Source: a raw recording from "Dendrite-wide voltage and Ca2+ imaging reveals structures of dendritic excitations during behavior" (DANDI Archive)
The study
The authors image voltage and calcium together across the dendrites of mouse hippocampal neurons during behaviour, to ask how electrical excitations and calcium signals are organised over the dendritic tree.

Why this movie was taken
It is one recording of a collection from several mice, not chosen for its content, and may be uneventful. Mouse C022 (male, C57BL/6J, 129 days), hippocampal CA2, seen from the side through an implanted prism with a spinning-disk one-photon microscope. One or a few neurons carry AAV-delivered Voltron2 (JF608 dye, voltage) and GCaMP8m (brighter when calcium rises). Only GCaMP8m (488 nm excitation) is shown; the 1 kHz voltage channel is not. Top: fluorescence, fixed contrast, gamma 0.7. Bottom: same field, dF/F against each pixel's 30th percentile in the clip, -1% (black) to +29% (white), slow fading divided out, lightly smoothed, dim pixels damped. The clip is 200 frames over 57.52 s (about 0.29 s each, 12 raw frames averaged), an excerpt from mid-recording, so faster events are blurred. Rigid motion correction was applied; leftover motion can outline edges and specks. No usable behaviour or reward times; no scale; the view may be rotated or mirrored.

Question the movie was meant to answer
Does GCaMP8m fluorescence change in this field during behaviour and, if so, where, when and over what extent?

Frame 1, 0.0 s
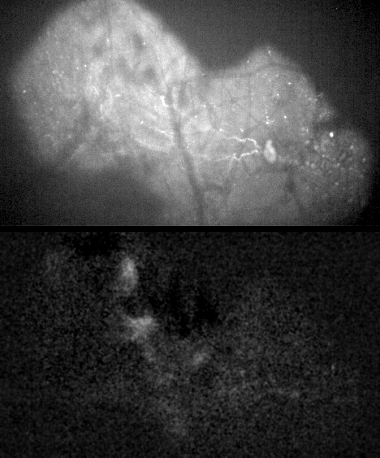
The system is a sparsely labelled neuron of hippocampal CA2 in an awake mouse, seen side-on, so that a long stretch of its dendritic tree lies in view. The bright oval body is probably its soma, and two winding processes beside it run toward the large dark blood vessel, where blood absorbs the light; finer branches appear beyond the vessel, though whether they belong to the same cell is unclear. In hippocampal pyramidal cells generally, synaptic input and back-propagating spikes depolarise dendrites and open voltage-gated calcium channels and NMDA receptors. Bursts and dendritic plateau potentials admit much more calcium than single spikes. GCaMP8m reports that calcium, so the recording asks whether it rises in one branch, across the tree or in the soma too.

At this moment the soma and the two clear dendrites sit near baseline, with no dF/F signal tracing them; a faint streak on the soma's far side is barely above noise. GCaMP8m is modestly raised instead in diffuse patches beyond the vessel. Their soft edges suggest out-of-focus labelled cells or neuropil, although tissue movement or blood-volume changes could contribute, as the neighbouring below-baseline areas hint. One frame cannot show whether these patches are rising or decaying.

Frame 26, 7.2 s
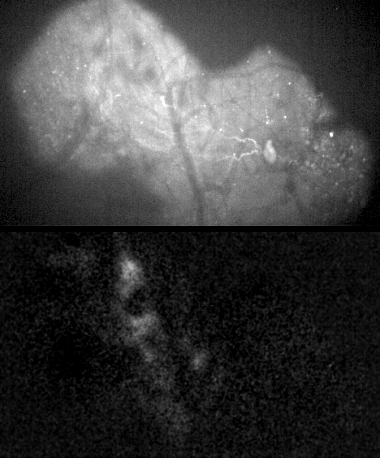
One thin neurite far beyond the vessel underwent a brief, local calcium rise. At 4.9 s GCaMP8m traced a long, kinked, unbranched stretch of it, with fluorescence also rising in the raw view. The stretch was dark at 3.5 s and back near baseline by 6.1 s. Nearby structures did not brighten with it, which argues against a focus shift.

The bright soma and its two clear processes stayed quiet, so this was not an event involving their whole cell. If the neurite is a dendrite, a local spike or plateau, opening NMDA receptors and voltage-gated calcium channels, could explain a signal confined to one branch. An axon, or a dendrite whose other parts lie out of focus, remains possible, because no parent soma can be traced.

The diffuse patches persist throughout, varying only slightly. They are therefore probably not a single decaying transient, and sustained activity or slow tissue or blood-volume change fits better.

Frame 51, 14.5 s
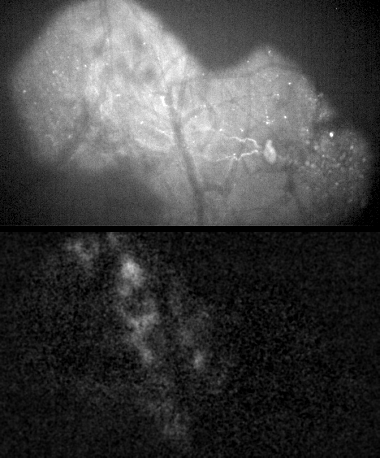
Thin neurites beyond the vessel briefly took up calcium at 13.3 s, while the bright soma and its two clear processes stayed near baseline. GCaMP8m again traced the kinked neurite far beyond the vessel, weakly and for about 0.3 s. A shorter kinked segment nearer the vessel rose with it, was still visible at 13.6 s and had gone by 13.9 s. Synaptic input or dendritic spikes confined to distal branches could do this. Their simultaneity suggests one cell's branches or shared input, but no connection is visible.

The diffuse patches beyond the vessel collapsed and rebuilt around this. They were present at 8.4 s, mostly below baseline by 9.5 s, back at three compact sites by 11.0 s and spreading by 14.5 s. The uppermost lies on a dark, probably vascular spot, where raw fluorescence swung from about 4% above its usual level to 9% below it. More blood absorbing more light would explain this drop, and the recovery at fixed sites, better than a pause in neural activity. In mouse cortex, blood shadows alone can change fluorescence as much as activity sensors do [PMC12119086]. Some neuropil calcium may still contribute.

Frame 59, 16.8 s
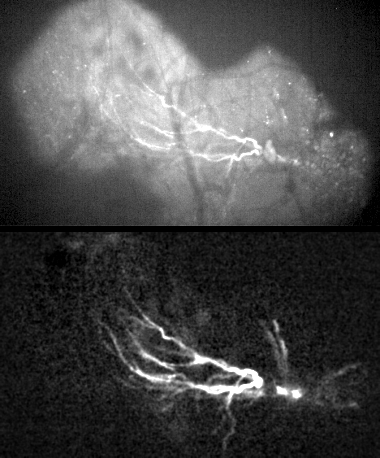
The neuron that had stayed quiet has now fired a calcium event across almost its whole visible dendritic tree. At 16.5 s GCaMP8m rose weakly, mainly in the two processes next to the soma. By 16.8 s these and their long branches beyond the vessel exceeded the display ceiling, and thinner processes lit up on the soma's opposite side. The shared event confirms that many branches beyond the vessel belong to this cell. The layout suggests an early-forking apical tree with basal dendrites opposite.

A burst or complex spike, with back-propagating spikes and perhaps plateau potentials opening calcium channels throughout the tree, is the likeliest cause. The early near-soma signal fits this, but the frames are too slow to establish direction.

The oval body itself barely changed. High resting fluorescence could mask a somatic rise, and its larger volume would slow one; alternatively, it may not be this cell's soma. The diffuse patches had already been fading.

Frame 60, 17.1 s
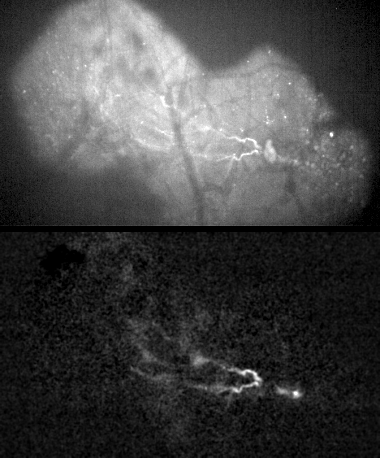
The neuron is already clearing the calcium from its burst, and no second discharge has sustained it. Within one frame the long branches beyond the vessel fell to about a fifth of their peak or less, and so did the thin processes on the oval body's opposite side; the raw fluorescence dimmed too. GCaMP8m stays clearly raised in the two winding processes next to the oval body and in the short bright segment on its other side, where a compact spot still holds about half of its rise.

This fits a brief influx followed by buffering and removal by pumps and exchangers, reported by a fast-decaying indicator. Thin dendrites, with more membrane per volume, generally clear calcium faster, which could explain why the near-body segments stay bright longest. The compact spot did not saturate in the raw fluorescence, so its slower fall is real and not just the result of a higher peak. Calcium entry that lasted longer there would also fit.

The oval body shows no delayed rise, which weakens the idea that its volume merely slowed a somatic signal. Masking by high resting fluorescence, or its being another structure, remains possible.

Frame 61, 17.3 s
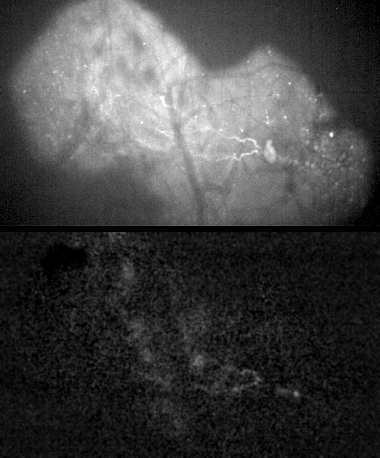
The neuron has nearly finished clearing its burst calcium, within about a second of the rise. In one frame GCaMP8m in the two winding processes fell from strong to a faint outline, and their long branches beyond the vessel can hardly be separated from background. Those long branches had lost about four-fifths of their signal in the first 0.3 s, a half-time near 0.1 s. That is close to the indicator's own speed, since GCaMP8m responses in fly visual neurons halve in about 0.14 s [PMC10060165]. Calcium entry had therefore largely stopped by 17.1 s, which argues against a plateau still holding channels open near the oval body.

A small compact spot on the oval body's opposite side still holds about a fifth of its rise, having kept half at 17.1 s, when most thin branches kept a fifth or less. A thicker part of a dendrite that clears more slowly would explain this. The soft patch near the vessel, beside the upper process, dims less than the process, and other patches beyond the vessel remain. They do not follow the burst, so they are probably not this cell's calcium. The oval body still shows no delayed rise.

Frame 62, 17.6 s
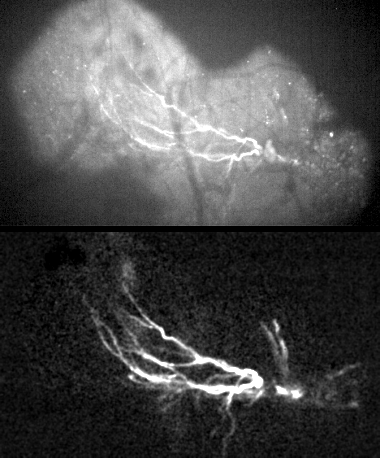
The neuron has fired again, about 0.8 s after the first tree-wide event and just after its calcium had almost cleared. Within one frame GCaMP8m went from faint outlines to above the display ceiling in both winding processes and their long branches beyond the vessel. Short side branches near the body, paired processes rising beside it and fine dendrites on its far side also filled, and the raw fluorescence brightened too. A second burst or complex spike, invading the whole arbor by back-propagation, is the likeliest cause, perhaps with dendritic plateaus. Ongoing excitatory drive could produce such repeats, but the input is not visible.

The raw fluorescence was not clipped in the thinner branches, so the two events can be compared there. The compact spot opposite rose equally in both, while the paired processes and long branches rose somewhat more the second time, by roughly 10 to 40%. The second burst therefore invaded the thin dendrites at least as well as the first.

The two processes converge on one side of the oval body and the short bright segments start on the other, which supports its being this cell's soma. It still shows a gap in dF/F, so a high resting signal or small fractional rise is the likelier explanation.

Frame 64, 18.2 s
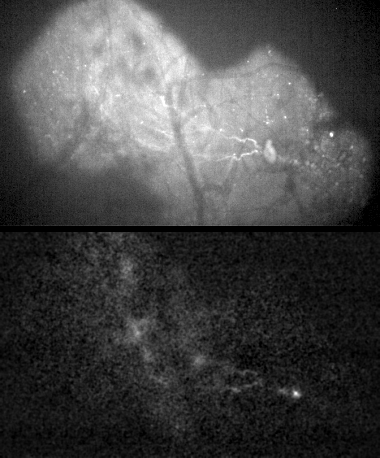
The neuron has cleared its second burst as quickly as its first, and no third discharge has followed by 18.2 s. At 17.9 s GCaMP8m had already dropped to between a fifth and a third of its peak in the long branches beyond the vessel, the paired processes beside the body and the finest dendrites, but stayed strong in the two winding processes next to it. By 18.2 s these too were faint outlines.

The compact spot on the oval body's opposite side again outlasts the rest: it keeps about two-thirds of its rise at 17.9 s and over a third at 18.2 s, when the paired processes and most long branches are back at baseline. The same order after both bursts suggests a stable property of the tree, and because the spot was not clipped in the raw fluorescence, slower clearance explains it better than a larger peak alone.

The soft patch near the vessel overlies the upper process's fork, but it was present before the cell fired and does not follow the bursts, so most of it is probably not calcium in this branch point. The oval body rose by only a few per cent with the burst and dimmed again with the dendrites, as light scattered from them would. Its somatic calcium therefore remains unresolved.

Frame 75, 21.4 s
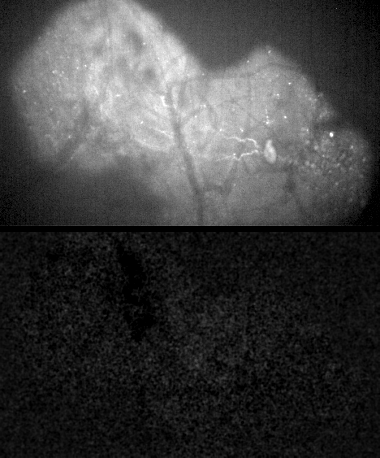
The neuron fired a third tree-wide calcium event, weaker at its peak but longer than the first two, then fell silent. It began by 18.5 s in the winding processes, peaked around 19.1 s across their branches beyond the vessel, the paired processes and the compact spot, and reached about 70% of the earlier rise at the spot and less in thin branches. The near-body processes stayed high for about 0.9 s. Calcium entry was therefore prolonged or renewed, by a longer burst, a plateau or repeated discharges.

The upper branch kept its calcium longest among the long branches. At 19.4 s its outer part was still near its peak, when the other long branches had halved and the paired processes had fallen to a quarter. It could still be traced at 19.7 and 19.9 s, after the others had gone. Entry was probably sustained locally there, perhaps by a dendritic plateau. The compact spot again faded slowly, leaving only a trace by 20.8 s.

The soft patch at the fork outlasted its branches, so it is probably a separate, non-firing signal. The diffuse patches were bright as the dendrites cleared, then collapsed by 21.4 s into an elongated band below baseline along dark, probably vascular spots. A change in blood volume fits this best.

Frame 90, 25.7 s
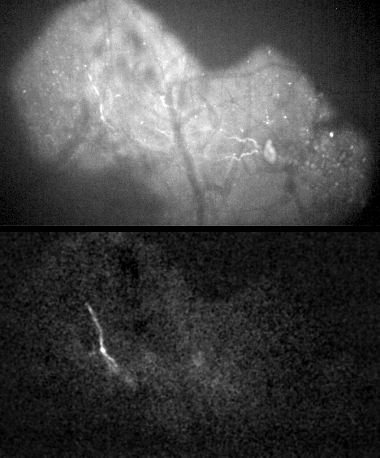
A thin neurite far beyond the vessel took up calcium while the neuron that burst earlier stayed silent. At 24.9 s it was at baseline; by 25.7 s GCaMP8m traced its kinked course strongly, and it stands out in the raw view too. Its course resembles that of the 4.9 s event, so probably the same process was recruited again. A faint stub at the bright kink qualifies my earlier "unbranched", hinting at a branch point or swelling. Toward the vessel the signal blurs, probably where the process leaves focus, so its parent cell remains unknown. A local dendritic spike is possible, but so is firing of another cell with only this stretch in focus.

The diffuse sources flickered out of step: the uppermost patch rose by 22.0 s, was gone at 22.8 s, returned, and was below baseline at 24.9 s, while patches nearer the vessel persisted then. That argues against one shared pause. The uppermost patch lies close to dark, probably vascular spots, so blood-volume change or movement remains a serious alternative there.

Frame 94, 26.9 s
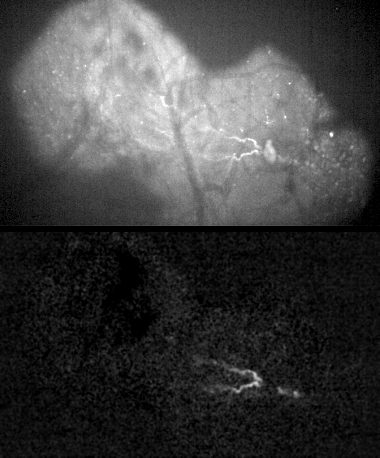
The neuron has become active again about six seconds after its last discharge had cleared, but this time calcium has risen mainly near the oval body. GCaMP8m faintly outlined the two winding processes at 26.6 s, and by 26.9 s it was strong in them and in the short segment with the compact spot on the body's opposite side. Their outer stretches toward the vessel are weak, and the long branches beyond it are not traced. One or a few spikes that fade as they back-propagate could do this. It could also be the start of a larger event, since the 16.5 s rise began the same way. The oval body again shows no dF/F rise.

The far neurite stayed bright through 26.0 s, then was almost dark by 26.3 s, before this rise. The two being active at different times favours separate cells, though a local event in a shared cell remains possible.

The below-baseline zone spread progressively around the dark, probably vascular spots as the diffuse patches faded, which strengthens blood-volume change or movement as its cause.

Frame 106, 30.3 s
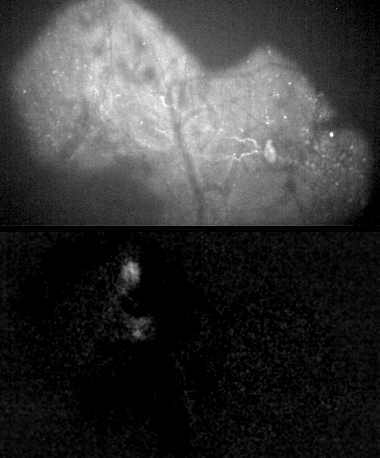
The neuron cleared its near-body calcium without going on to a tree-wide event. The winding processes and the segment opposite were back at baseline by 27.2 s, one frame after their peak, and stayed silent. After the first two full events the compact spot still held at least half of its rise one frame later, so this smaller influx had probably already stopped within the 26.9 s frame. A few spikes, or a weak burst that faded along the dendrites, fits best.

Beyond the vessel, the signal is now probably vascular. Diffuse patches rose at 28.0 s and had mostly gone by 29.2 s. By 30.3 s two compact patches stood inside a broad below-baseline zone. The upper patch lies where a dark, probably vascular spot sat at 26.9 s, and that shadow has now lightened. Tissue specks stayed in register and about equally sharp throughout, so changing blood absorption explains these paired gains and losses better than calcium or sideways movement. A small depth shift or some neuropil calcium may contribute.

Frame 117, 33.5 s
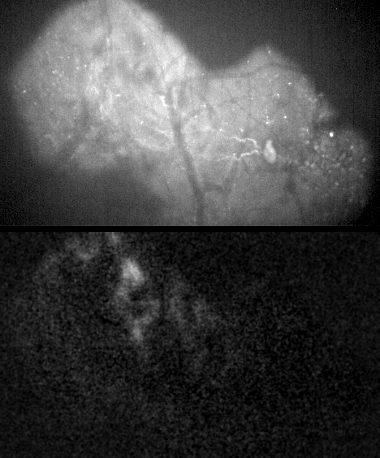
The neuron stayed silent through this interval: neither the winding processes beside the oval body nor their branches beyond the vessel show a GCaMP8m rise, and the far neurite is quiet too. About six seconds have now passed without a resolved event in the cell since its weak near-body response cleared. Subthreshold input or isolated spikes admitting little calcium could still be occurring.

The tissue beyond the vessel instead recovered slowly from its broad below-baseline state. The two compact patches persisted while the surrounding deficit filled in over about two seconds; by 33.5 s weak signal formed a partial ring around a dark, probably vascular spot and reached toward the large vessel. The dark spots look softer because they have lightened, while tissue specks nearby stay in place and lose almost no sharpness. Falling blood volume, with less light absorbed, therefore explains this gradual, vessel-related pattern better than a burst or a tissue shift. Slow neuropil calcium cannot be excluded.

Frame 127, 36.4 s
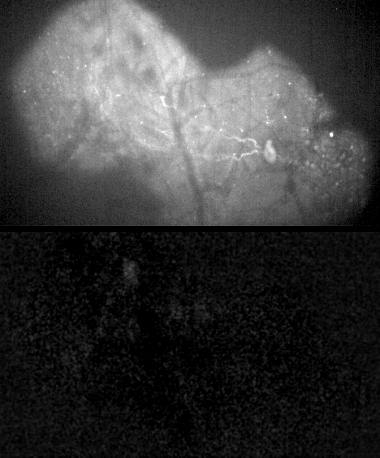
The neuron has stayed silent, with no GCaMP8m rise in the winding processes, their branches beyond the vessel or the far neurite. It has now gone about nine seconds without a resolved event since its weak near-body response cleared, so its three close discharges look like a brief active episode rather than a steady rhythm. Subthreshold activity would not show here.

The tissue beyond the vessel kept passing through recurring states. The compact patches gave way by 34.4 s to weak signal nearer the large vessel and a thin line near the tissue edge, and almost everything had faded by 35.0 s. Two patches were back at their earlier sites by 35.6 s, then dimmed by 36.4 s as a below-baseline zone spread between and below them. The dark, probably vascular spots are deeper in the raw view than at 33.5 s, whereas nearby specks neither moved nor changed much in sharpness. Vessels repeatedly filling and emptying of blood would explain this, and would also explain why the patches return to fixed sites. Calcium in out-of-focus cells is not needed, though it cannot be excluded.

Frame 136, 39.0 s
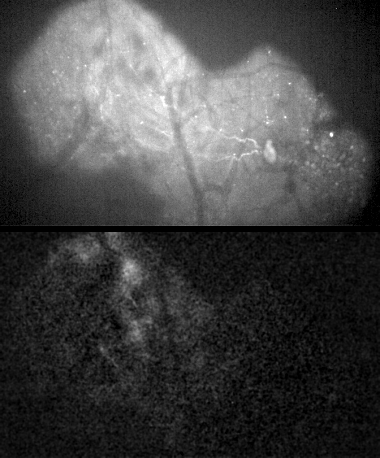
The neuron broke about ten seconds of silence with a single, brief calcium event that favoured one of its long branches. At 37.3 s GCaMP8m barely rose near the oval body. At 37.6 s it strongly filled both winding processes, weakly filled the short segment opposite, and followed the middle branch, which joins the lower process, far beyond the vessel; by 37.9 s all had cleared. The near-body rise was about as strong as at 26.9 s, when no long branch was traced. The upper branch stayed dark beyond the vessel even in the raw fluorescence, so the below-baseline zone there was not hiding it. How far calcium spreads is therefore not set by near-body strength alone. Spikes may have propagated better into this branch, or local input may have boosted them there.

Beyond the vessel, the diffuse patches returned at 38.7 s and broadened by 39.0 s. The dark, probably vascular spot under the uppermost patch lightened by about 14% in 0.6 s, so a fall in blood absorption is likely, though so fast a change leaves room for a small depth shift. The far neurite's kinked stretch rose weakly for one frame at 39.0 s, while the main dendrites stayed quiet.

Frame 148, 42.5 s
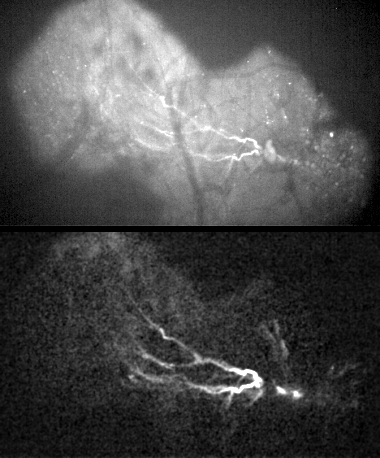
The neuron has returned to tree-wide firing with two separate calcium events, and both built up more slowly than its first two bursts. The first began in the winding processes by 40.5 s and stayed high across the tree from 40.8 to 41.0 s. At 41.3 s only the near-body processes and compact spot were faintly outlined, and almost nothing remained by 41.9 s. The second began at 42.2 s, strongest near the body and already following the middle branch, and by 42.5 s filled both winding processes, their branches beyond the vessel, the paired processes beside the oval body and the segment opposite. It therefore needed fresh calcium entry. A rise over several tenths of a second suggests a longer burst, a plateau or repeated discharges in each event. The paired processes and the lower branch are already slightly brighter at 42.5 s than at the first event's peak.

The oval body brightened by only a few per cent with each event, far less than the dendrites on either side, so a somatic rise remains unresolved.

At 39.6 s a soft patch was bright at the upper process's fork while its branches were dark, and sharp deficits beyond the vessel came and went by 41.9 s without following the dendritic events. Both support a vascular origin.

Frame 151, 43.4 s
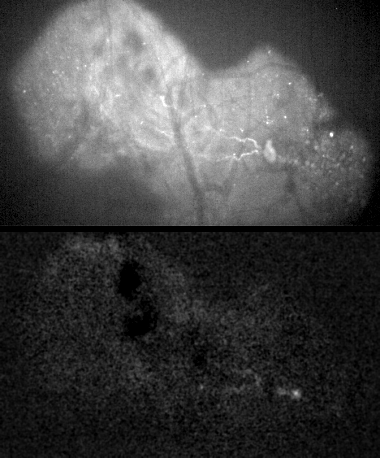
The neuron extended its latest discharge, then shut it off abruptly. From 42.5 to 42.8 s GCaMP8m rose further and reached thinner branches, including a second twig at the bright kink beyond the vessel and a fine process descending near the oval body. At 43.1 s the whole tree was falling together. The paired processes still held about 60% of their peak, the long branches between 40 and 80%, with the lower branch highest, and the compact spot nearly 90%. By 43.4 s only faint near-body outlines and the compact spot remained. One frame after the early bursts the thin branches had kept only about a fifth, so calcium entry here was probably sustained or renewed up to about 43 s, by a longer burst or a plateau, before it stopped throughout the tree. Which of these occurred needs the voltage channel.

Below-baseline zones grew over the dark, probably vascular spots from 42.8 s, while the dendrites were still strong, and another appeared at the upper process's fork by 43.4 s. This favours blood absorption there, including for the soft fork patch.

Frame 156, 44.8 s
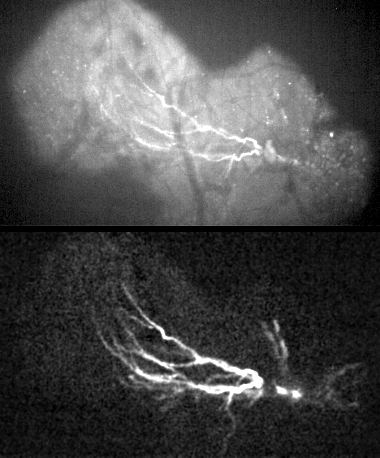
The neuron finished clearing its calcium, stayed quiet for about half a second, then discharged across its whole visible tree. The compact spot again cleared last, fading by 43.9 s, and no dendrite was clearly traced at 44.2 or 44.5 s. By 44.8 s GCaMP8m exceeded the display ceiling in both winding processes and much of their branches, including fine twigs far beyond the vessel. The paired processes, the thin descending branch and a spray of probable basal twigs filled too. With no clear precursor, unlike at 16.5 s, and full size within one frame, calcium must have entered rapidly throughout the arbor, most likely during a burst or complex spike, perhaps with plateaus.

This third full event in about four seconds makes a second active episode, more widely spaced than the first. In the thin branches it is larger than the two slower events before it.

The middle of the oval body brightened by about 6% in the raw fluorescence, against tens of per cent in the dendrites that meet it. Light scattered from those dendrites could account for that much. High resting signal could hide a somatic rise, or the body may be a separate structure.

The vessel-related deficits shrank while the dendrites were silent, so they do not simply mirror calcium in the tree.

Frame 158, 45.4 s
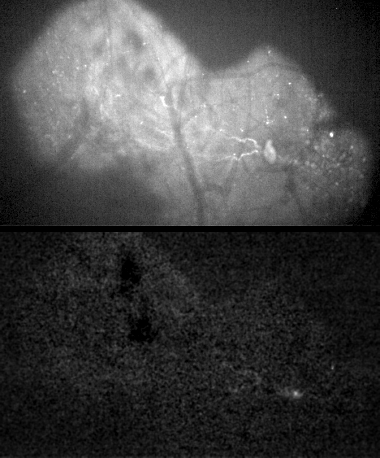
The neuron ended this discharge quickly: calcium entry had probably largely stopped by 45.1 s, with no sign of the prolonged or renewed influx seen at 42.2 to 43.1 s. By then GCaMP8m had fallen to about a tenth to a quarter of its peak in the paired processes, the descending branch, the probable basal twigs and the long branches beyond the vessel. It stayed strong in the near-body processes and the segment opposite, whose compact spot held about 60%. By 45.4 s only this spot clearly remained, at a quarter of its rise. This repeats the clearing order of the first two bursts, so a single short burst or complex spike is likeliest.

The oval body dimmed slightly with the dendrites and showed no delayed rise. Tissue specks stayed in register and about equally sharp, so the loss of the fine branches is calcium clearance rather than a change of focus.

Dark vascular spots deepened to about 10% below their usual level by 45.4 s. Such deficits have now followed two discharges. A shared behavioural movement, or blood flow responding to activity, could link them, though two cases are too few to tell.

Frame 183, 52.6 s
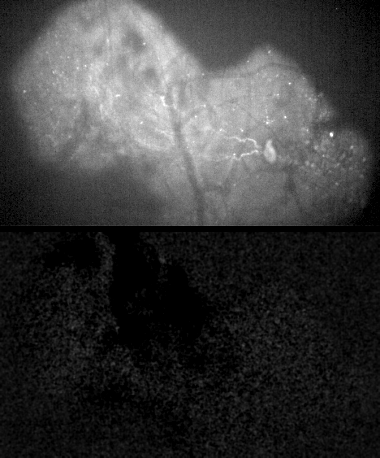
The far neurite took up calcium again while the neuron that had burst showed no near-body GCaMP8m rise. GCaMP8m traced its familiar kinked course from 47.4 s, was brightest at 47.7 s and faded by 48.3 s, about as long as a prolonged dendritic event. A faint, thin segment with one bright point, nearer the vessel, rose at about the same time. It lies on the kink of the main neuron's upper branch, as the segment at 13.3 s did. That branch therefore probably took up a little calcium on its own, through local synaptic input or a dendritic spike that did not engage the rest of the tree. In CA2 slices, distal entorhinal input evokes such local dendritic spikes [PMC4270080].

The far neurite's kinked stretch runs apart from the main neuron's branches and stayed dark during its tree-wide events, so it probably belongs to another cell. Its pairing with the upper branch at 13.3 and 47.7 s suggests shared distal input, although it was active without that branch at 4.9 and 25.7 s. The upper-branch rise is weak, and a second process lying over it cannot be excluded.

From 49.1 s, deficits at the probably vascular spots deepened, then merged by 52.6 s into a broad below-baseline zone like that at 30.3 s. No discharge preceded this, so blood-volume change fits best.

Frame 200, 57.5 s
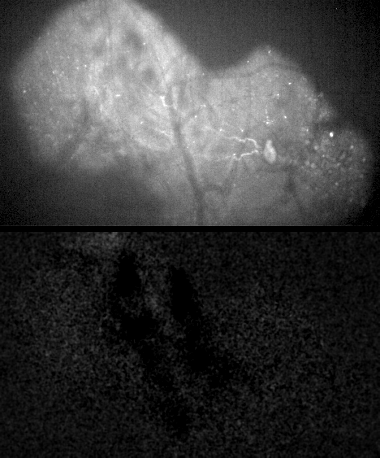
The neuron ends the clip silent: no GCaMP8m rise traces its winding processes, their branches beyond the vessel or the far neurite. No discharge has appeared in it since 44.8 s, so the second active episode ended as abruptly as the first. Isolated spikes admitting little calcium could still be occurring.

The tissue beyond the vessel went through another vascular cycle. The broad deficit was largest at 53.5 s, when the deepest spot was over 20% below its usual level, then shrank as two compact patches rose at their familiar sites by 54.9 s. By 55.8 s those sites had reversed to below baseline, while a soft patch grew near the tissue edge; by 57.5 s the deficits had lengthened into roughly parallel bands. Such a sign reversal, on dark, probably vascular spots in tissue that stays in register, fits changing blood absorption and not calcium sources at fixed sites.

Calcium in this field thus ranged from near-body responses, once with a single long branch, to tree-wide events clustered in two episodes. Separate events occurred in the far neurite, twice with a weak rise on the neuron's upper branch.

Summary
This CA2 neuron admits calcium into its dendrites when they depolarise strongly, then clears it within about a second. Two winding processes, probably an early-forking apical tree as is typical of CA2 [PMC4270080], feed long branches beyond the vessel; short segments opposite are probably basal. GCaMP8m traced three tree-wide events (peaks at 16.8, 17.6 and 19.1 s), a weak near-body response (26.9 s), an equally weak one that also followed the middle branch (37.6 s), then three more tree-wide events (peaks near 41.0, 42.8 and 44.8 s). Bursts or complex spikes back-propagating through the tree, perhaps with plateaus, are the likeliest cause. Three events (16.8, 17.6 and 44.8 s) rose and fell like single short bursts, while those at 18.5, 40.5 and 42.2 s built up over several tenths of a second. Calcium faded last near the body, where clearance itself was slower. No discharge was seen after 44.8 s.

A kinked neurite far beyond the vessel rose separately at 4.9, 25.7 and 47.7 s and weakly at 13.3 and 39.0 s. Its kinked stretch does not overlap this neuron's branches and stayed dark in all six tree-wide events, so it probably belongs to another cell. Diffuse patches and deficits sit on dark vascular spots and were probably mostly blood absorption.

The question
Yes, GCaMP8m changes in this field, and the movie answers where, when and how far clearly for the bright dendrites. Frames at 16.8, 17.6, 18.8, 40.8, 42.5 and 44.8 s show almost the whole visible tree; 26.9 s shows mainly near-body processes and 37.6 s adds one long branch. Frames at 4.9, 25.7 and 47.7 s show the far neurite without the tree, apart from a weak spot on the upper branch at 47.7 s.

The answer is only partial elsewhere. The oval body rose only a few per cent, no more than scattered light might give, and diffuse signals mix with blood-volume change and perhaps slight depth shifts. Clipping hides peak sizes only in the brightest dendrites; in thin branches the second event was the largest. Without behavioural times or voltage, neither triggers nor spike patterns can be assigned.

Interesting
1. At 13.3 and 47.7 s a segment of this neuron's upper branch rose weakly while its near-body dendrites were dark, together with the far neurite. Shared distal input, with local dendritic spikes, could do this. Confidence is low to moderate, because the rises are small and an overlying process is possible. Voltron2 in the upper branch, the near-body dendrites and the far neurite would test it.

2. The responses at 26.9 and 37.6 s were equally strong near the body, yet only the second followed the middle branch, and that branch also rose early at 42.2 s. Spike propagation or local input may favour it. Confidence is moderate, from few events. Comparing calcium in each branch with 1 kHz spike counts would test it.

3. The outer upper branch stayed near its peak at 19.4 s, when the other long branches had halved, and was still visible at 19.9 s. After the short bursts it fell as fast as they did, so local calcium entry was probably prolonged there. Confidence is moderate, because it happened once. Dendritic voltage at that moment would show whether a plateau held the branch depolarised.

